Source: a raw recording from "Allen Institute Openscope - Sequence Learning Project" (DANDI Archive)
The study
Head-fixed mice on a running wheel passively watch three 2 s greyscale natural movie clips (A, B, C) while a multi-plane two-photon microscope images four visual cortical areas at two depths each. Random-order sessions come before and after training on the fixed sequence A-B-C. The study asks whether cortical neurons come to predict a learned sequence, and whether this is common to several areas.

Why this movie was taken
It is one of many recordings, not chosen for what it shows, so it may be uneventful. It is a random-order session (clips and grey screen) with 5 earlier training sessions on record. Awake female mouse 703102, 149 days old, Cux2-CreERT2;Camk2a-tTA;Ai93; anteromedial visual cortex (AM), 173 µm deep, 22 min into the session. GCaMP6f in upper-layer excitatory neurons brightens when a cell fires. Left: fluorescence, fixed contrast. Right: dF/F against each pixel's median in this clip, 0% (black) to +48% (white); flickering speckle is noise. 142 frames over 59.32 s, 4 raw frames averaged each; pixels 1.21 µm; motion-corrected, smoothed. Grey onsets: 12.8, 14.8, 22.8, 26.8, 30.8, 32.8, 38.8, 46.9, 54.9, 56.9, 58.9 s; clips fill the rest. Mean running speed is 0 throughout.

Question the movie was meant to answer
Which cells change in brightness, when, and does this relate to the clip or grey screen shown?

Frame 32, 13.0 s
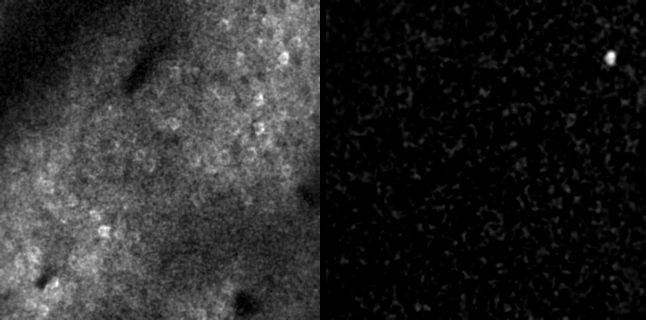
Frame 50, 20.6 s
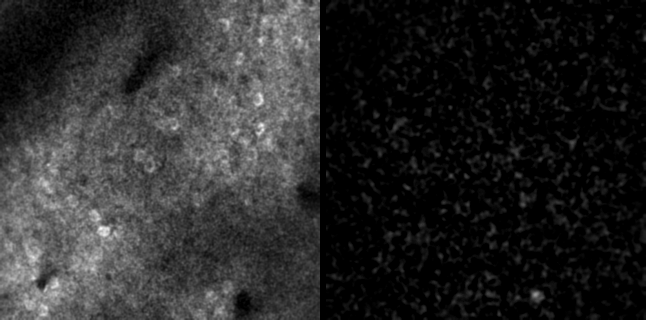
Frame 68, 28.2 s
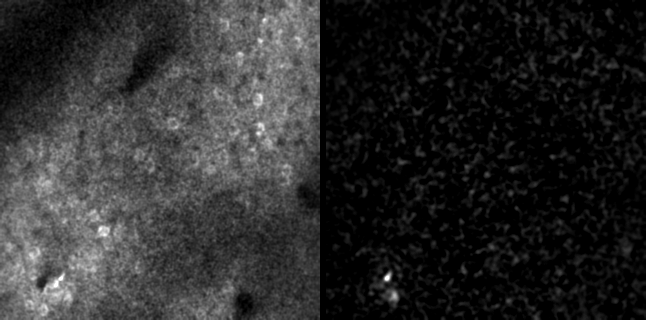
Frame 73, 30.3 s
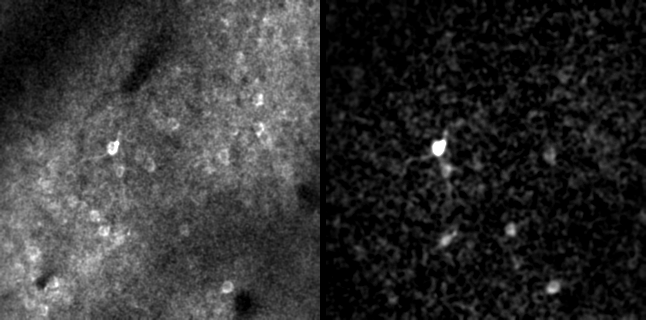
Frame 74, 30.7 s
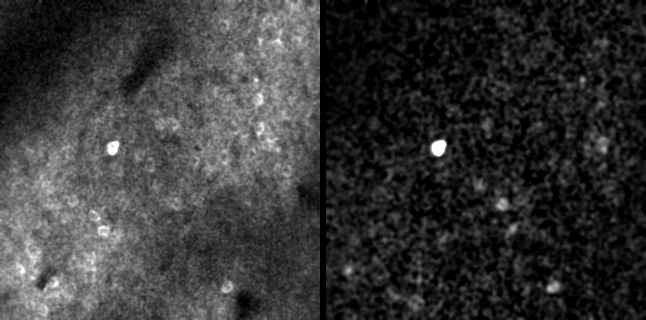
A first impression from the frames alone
Different dendritic branches light up in separate bursts of the same neuron. The pair neuron exceeds the dF/F scale at about 1.1-1.3 s into clip A at 10.1 and 21.9 s, but its lit arbor differs. At 10.1 s a thick process toward the dark shadow dominates. At 21.9 s that process is short, while a long beaded process toward the upper vessel and finer side branches light up. The vessel-side soma also has a diffuse arc beside it at 4.6 s and thin straight processes at 50.5 s. In other cortical neurons, backpropagating spikes and local synaptic or dendritic events can load branches unequally, so branch recruitment may vary while the somatic response to the same clip moment persists. A depth shift of a few micrometres, or a different moment within the burst, could also explain it.

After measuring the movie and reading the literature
Same neuron, three bursts: branch brightness differs, unproven
One nerve cell lit its branches in three bursts with unequal brightness, but one of the two main differences comes from a spot that also flashes without the cell, and the other, in a single branch in one burst, is too weakly tested to call real or chance.

The test that would settle this, branch signal against an unclipped soma over many showings of clip A with known depth, cannot be run on this excerpt. The claim kept is narrow: one neuron, three bursts, one movie.

The neuron's soma brightens after all eight A onsets, seven clearly and one weakly; its arbor is plainly visible in three, at 10.1, 21.9 and 50.06 s. The first reader saw two. The same set of processes appears in all three, with unequal brightness.

Of the two differences described, the one above the soma is probably not a branch switch. The long upper process has equal mid-segment signal in the first two bursts (190 and 192). The bright patch below it exceeds 4 sd in four frames of the clip, in two of them with the soma silent and no signal further up the process. A separate overlapping structure is favoured; a hot spot on the neuron's own dendrite is not excluded.

The other difference remains open. The south-east branch relative to the west one is 0.79+-0.14 at 10.1 s, against 0.29+-0.13 and 0.38+-0.07. In wider regions the ratios are about 1.63, 0.66 and 0.96, so the last burst is intermediate. A fixed branch pattern scaled per burst fails over all sectors (p=0.013) and is not rejected without the north sectors (p=0.30), but planted twofold changes were detected in only 44% of runs at that setting. The south-east sector alone gives p=0.005 at peak and 0.002 summed, weaker at other radii, uncorrected and chosen after viewing. Hand-traced ROIs without the patch also reject a fixed pattern at peak (p=0.009), though they were drawn on the lit frames.

Burst timing does not remove it: arbor signal drops strongly one frame after the peak, yet summing the frames of each burst leaves the south-east sector deviant. Averaging four raw frames into 0.42 s bins, clipping and spatial smoothing could all distort ratios. A single optical plane can hide or reveal a thin process with a micrometre of depth change. In-plane shifts are at most 0.1 pixel. Depth proxies built from two other-depth recordings show no large excursion, but one local proxy sets the 10.1 s frame apart and the other does not.

Two other sessions of the same mouse show no filled arbor in the events viewed. The vessel-side soma was not measured.

No source paper was found. Kerlin 2019 (PMC6821494) is nearest: mostly global dendritic events, with branch-level differences in task signals. What would be new, if real, is one AM branch varying between bursts to the same clip moment.

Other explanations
1. Branch-specific gain in the SE dendrite (local synaptic or dendritic event, or variable spike invasion). For: SE/W about twice as high at f25; the SE sector p values above. Against: strong in one burst of three, or weak in one of three, post hoc choice; corrected for 10 sectors the best value is about 0.02-0.05. About 25%.

2. Small depth change. Whole-field proxy: f25/f53/f120 at -0.64/-0.83/-0.20 sd and -1.81/-0.32/-1.11 sd. Local proxy around the cell: -0.44/0.78/0.61 sd (sd 0.061) with one reference and -1.86/-0.84/-2.41 (sd 0.038) with the other. With the first reference f25 does stand apart from f53 and f120, by about 0.07 of the plane difference; with the second it lies between them. In-plane shifts at most 0.1 px. Gross movement unlikely; a micrometre-scale shift is not excluded. About 10%.

3. Burst phase within the 0.42 s bin. For: arbor signal falls strongly in the next frame and the f25 burst began in f24. Against: summing does not remove the SE difference. A contributor at most.

4. Another cell's neurite along the SE branch. Against: continuous with the soma corner and no clear SE-only event. About 5%.

5. The north patch is a local hot spot on this neuron's own dendrite. It lies on the path of the north process; with no mid-north signal in f70 and f85 a separate structure is favoured, not shown.

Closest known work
PMC6821494 (Kerlin 2019; opened, passages read) is nearest: soma, dendrites and spines imaged together in mouse motor cortex including layer 2/3. Most dendritic transients coincide with global events; they state that local modulation of dendritic amplitude during global events is not ruled out, and report compartmentalized task signals. Here: AM, passive clips, one plane, no axial correction. Left as new, if real: the same layer 2/3 branch differing between bursts to the same clip moment in AM.

PMC8979587 (opened): layer 2/3 slices, spikes fail to evoke calcium in some branches but not sisters; a stable difference, not burst to burst.
PMC6974354 (opened): layer 5 tuft in awake V1, about 3% branch-specific transients.
PMC13050696 (opened): review of variable spike invasion in distal branches; says proximal invasion is often effectively deterministic.
PMC7318612 (not opened, opening seen): axial motion artefacts.

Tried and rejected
Branch/soma ratios: soma clipped in all bursts. PCA of static texture as depth proxy: about 1% variance per component, uninformative. Hand-traced ROIs: selection-biased, so angular sectors added. Planted branch changes in the sector test: twofold detected in 11-71% of runs, fourfold in 23-100% depending on radius and summing, so its non-rejections are weak. My first reading, that burst phase explains the SE difference, was withdrawn after a check.

